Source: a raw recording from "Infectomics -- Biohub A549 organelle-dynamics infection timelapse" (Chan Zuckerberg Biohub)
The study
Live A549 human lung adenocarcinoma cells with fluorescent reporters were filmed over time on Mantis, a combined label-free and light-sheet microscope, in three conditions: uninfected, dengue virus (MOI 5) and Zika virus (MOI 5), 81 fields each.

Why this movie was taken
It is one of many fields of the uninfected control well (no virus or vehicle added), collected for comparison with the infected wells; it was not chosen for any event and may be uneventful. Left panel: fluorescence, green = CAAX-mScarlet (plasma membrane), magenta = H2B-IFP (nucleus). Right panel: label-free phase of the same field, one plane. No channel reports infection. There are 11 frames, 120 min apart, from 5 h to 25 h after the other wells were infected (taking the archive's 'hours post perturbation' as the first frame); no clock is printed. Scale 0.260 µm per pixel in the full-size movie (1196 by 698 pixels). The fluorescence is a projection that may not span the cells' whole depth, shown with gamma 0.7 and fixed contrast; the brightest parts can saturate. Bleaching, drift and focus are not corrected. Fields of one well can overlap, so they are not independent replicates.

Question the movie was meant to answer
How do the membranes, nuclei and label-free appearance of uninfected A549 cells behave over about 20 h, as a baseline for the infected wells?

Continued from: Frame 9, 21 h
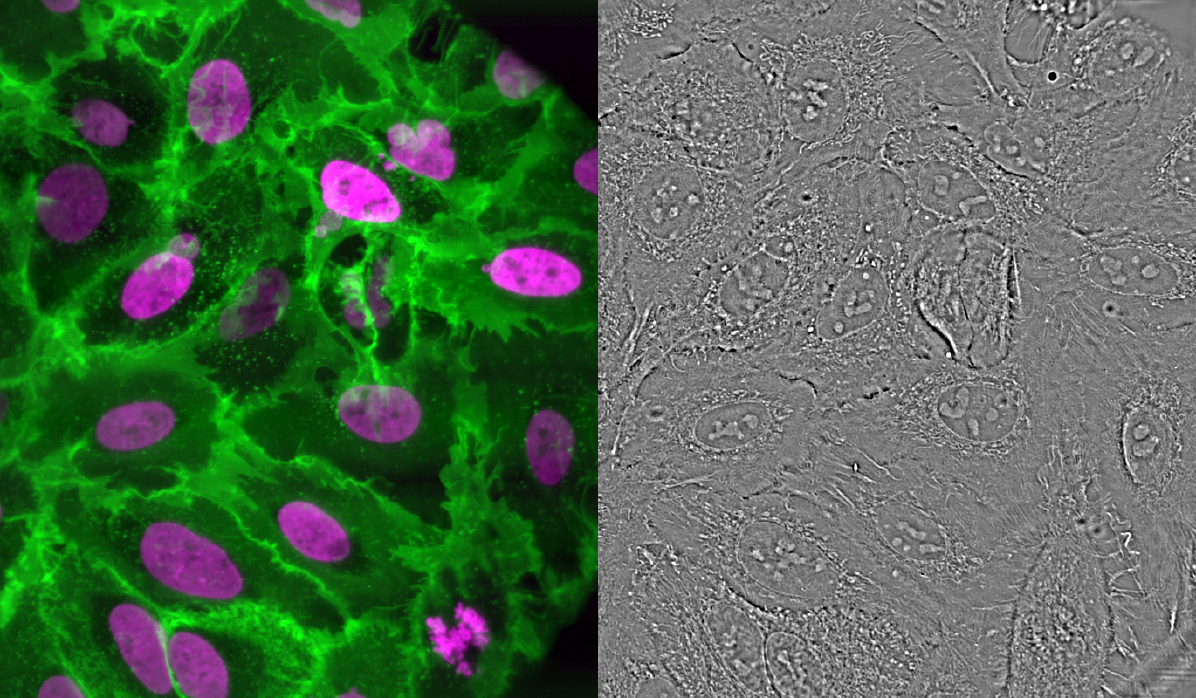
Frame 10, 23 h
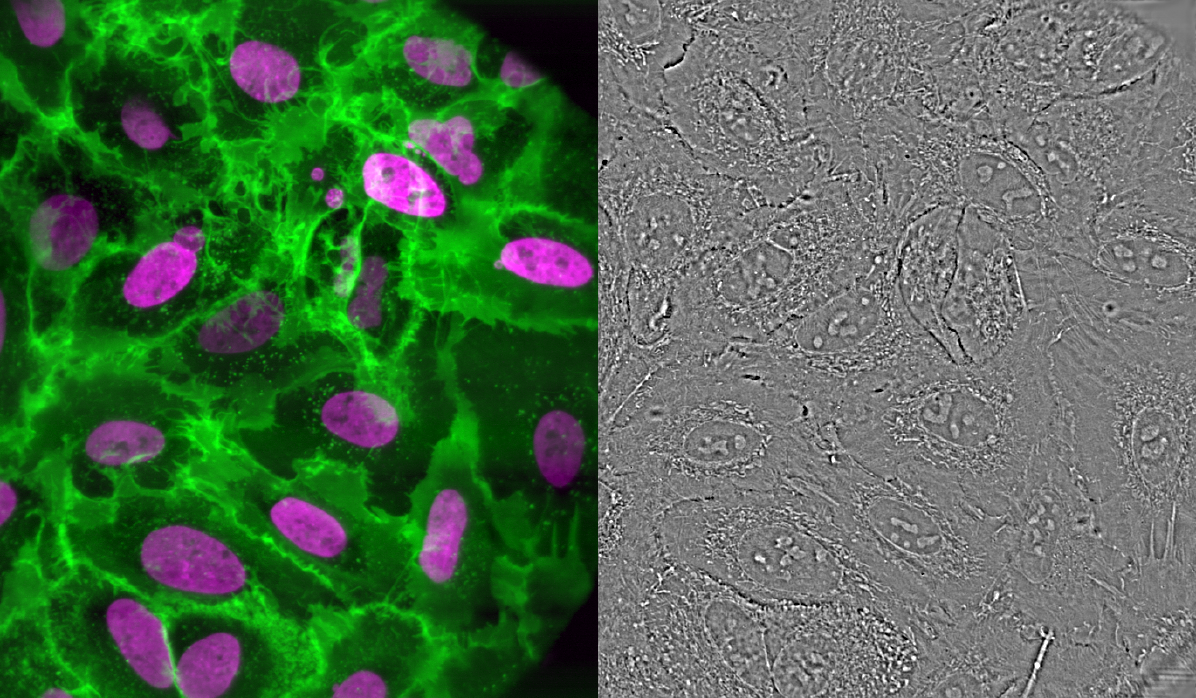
The cell that was in prometaphase at 21 h has probably completed mitosis. Its condensed chromosomes are gone, and a narrow, waisted interphase nucleus with label-free nucleoli now lies just above that site, in an elongated, spreading cell. This is plausibly one daughter. Its sister could be beyond the lit area or the field edge, so neither division nor equal segregation can be confirmed.

The compact pair has stayed alive and distinct rather than deteriorating. The folded CAAX boundary has straightened and the CAAX-poor oval has shrunk, while label-free shows two tapered cells still pressed together. Sustained confinement or poor spreading therefore remains likelier than death.

Two round H2B bodies now stand several micrometres clear of the bright nucleus, which has moved away from them. This makes separate micronuclei much likelier than blebs, though a membrane-rich overlap leaves their host cell uncertain. The budded nucleus keeps its bud, while lamellae and fine protrusions crowd the region above it, consistent with continuing migration and overlap.

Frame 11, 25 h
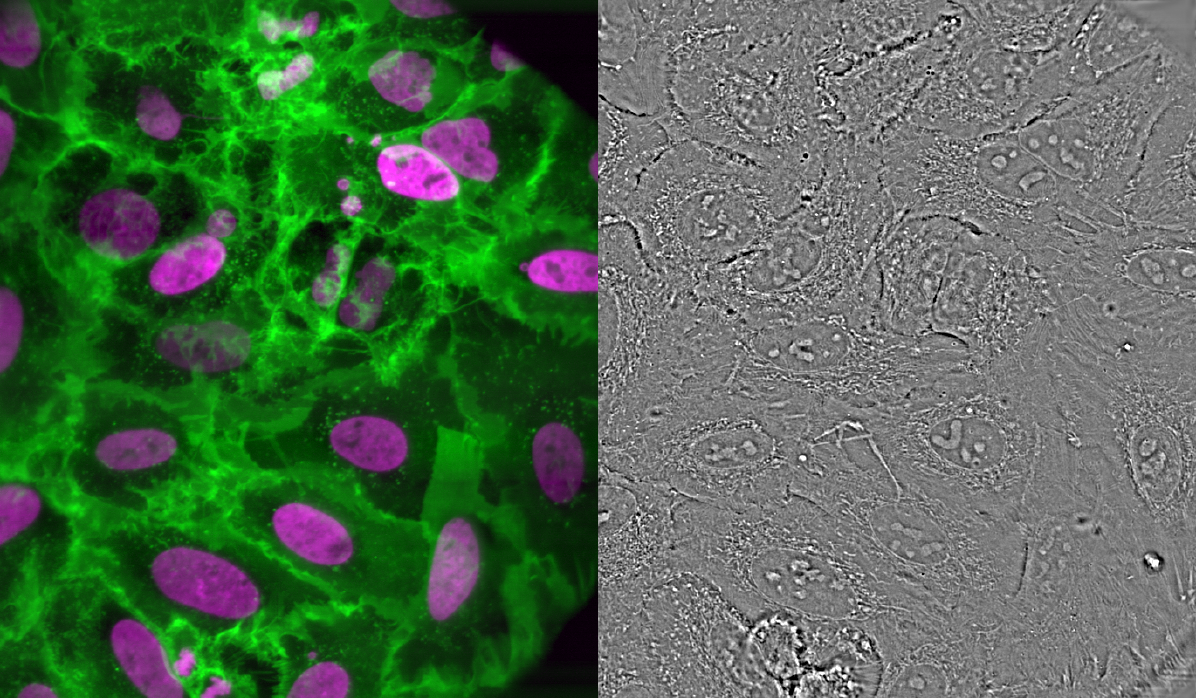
The sheet is still cycling at 25 h. Near the upper edge, a large smooth nucleus has been replaced by two smaller, lobed ones lying parallel under dense CAAX-positive membrane, probably daughters of a division missed between frames.

At the lower edge, one of two adjacent interphase cells has rounded up and is probably in late mitosis. Its H2B now forms two compact masses at least 11 µm apart, with CAAX-positive membrane between them, and a label-free outline as knobbly and refractile as that of the 7 h anaphase cell. Cortical blebbing is common at this stage. Two masses in separate compartments fit segregation better than apoptotic fragmentation, but the cell is clipped by the field edge, so death is not excluded.

The bud persists against its nucleus, round and bounded by its own label-free outline with a nucleolus-like body inside, as it has been since 5 h; it is probably a large micronucleus pressed against its neighbour. The dim nucleus with the short H2B point again trails a thread, about 12 µm long. This is the nucleus that has carried such threads since 9 h, so a lasting remnant of a chromatin bridge explains it better than fresh stretching.

The compact pair's label-free border has softened around still-lobed nuclei of unequal area, suggesting slow flattening some ten hours after division. Nuclear abnormalities thus persist without virus.

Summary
Uninfected A549 cells form a flat, motile sheet. Ruffles and lamellae keep remodelling their CAAX-rich contacts, and cells round up briefly to divide. The clearest division was in anaphase at 7 h, and its daughters had flattened by 9 h. A second cell pulled in from 9 h and rounded at 13 h amid retraction fibres. By 15 h it was most likely two cells, which stayed compact with lobed nuclei until their border began to soften at 25 h. A third cell had condensed chromosomes at 21 h and had left one probable daughter by 23 h. Other pairs, at 13, 15, 19 and 25 h, suggest divisions missed between frames, and a lower-edge cell was probably in late mitosis at 25 h.

Most interphase nuclei kept their nucleoli and returned to smooth shapes after deforming. Three nuclei carried small H2B bodies or a round bud from 5 h to the end. Two nuclei that parted after 7 h, probably sisters, trailed H2B threads toward each other at 9 h, and one still trailed a thread at 25 h.

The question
The movie answers this partly. It shows that uninfected cells stay largely spread, with changing membrane contacts, granular perinuclear cytoplasm and nucleolated nuclei (5, 11, 21 and 25 h). They also round, divide (7–9, 13–15, 21, 25 h) and carry lobed nuclei, probable micronuclei and a probable chromatin bridge, so none of these features alone would indicate infection. Other uninfected fields of this well also show mitoses and lobed or budded nuclei, although some began with more open space. No death is certain; the 25 h lower-edge cell is more likely dividing. Rates of division or death cannot come from one field sampled every two hours, and fluorescence brightness is not comparable over time because bleaching and focus are uncorrected.

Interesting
1. A probable chromatin bridge is the clearest segregation error. At 9 h the two nuclei were about 60 µm apart with threads in line; one still trailed H2B for about 34 µm at 15 h and 12 µm at 25 h. I am confident in the threads, fairly confident the nuclei are sisters, and unsure whether the bridge broke or only thinned below detection. Some bridges persist into interphase in other cells (PMC8505897). Faster imaging with GFP-BAF, which marks stretched bridges, and γH2AX staining would show when and whether it broke.

2. One nucleus's round bud and two other nuclei's H2B bodies last the whole movie in spread, living cells; micronuclei are likely for all three. The bud has its own label-free outline and nucleolus-like body. Lamin B1, cGAS and centromere staining with 3D imaging would test envelope integrity and origin. Ruptured micronuclei have been proposed to raise antiviral signalling through cGAS, but a single-cell test found them poor activators (PMC10837050), so an effect on this baseline is uncertain.

3. The 15 h daughters spread far more slowly than the 7 h division's daughters and than a pair seen in another control field, which flattened within two hours. Crowding, weak adhesion or uneven chromosome segregation could explain it. The delay is clear, its cause unknown. Faster imaging with paxillin and actomyosin reporters, at different densities, would separate these.

4. Late in the movie, fine CAAX texture rises in the upper cells (by roughly an eighth to a quarter at 23–25 h over 5–17 h) and by 25 h has fallen by about a fifth in the lower ones. Local crowding, overlap and the late upper division may drive protrusions there. I am moderately sure of the difference, less of the cause, since focus could contribute. Volumetric imaging and mapping membrane texture against local density across control fields would test this.

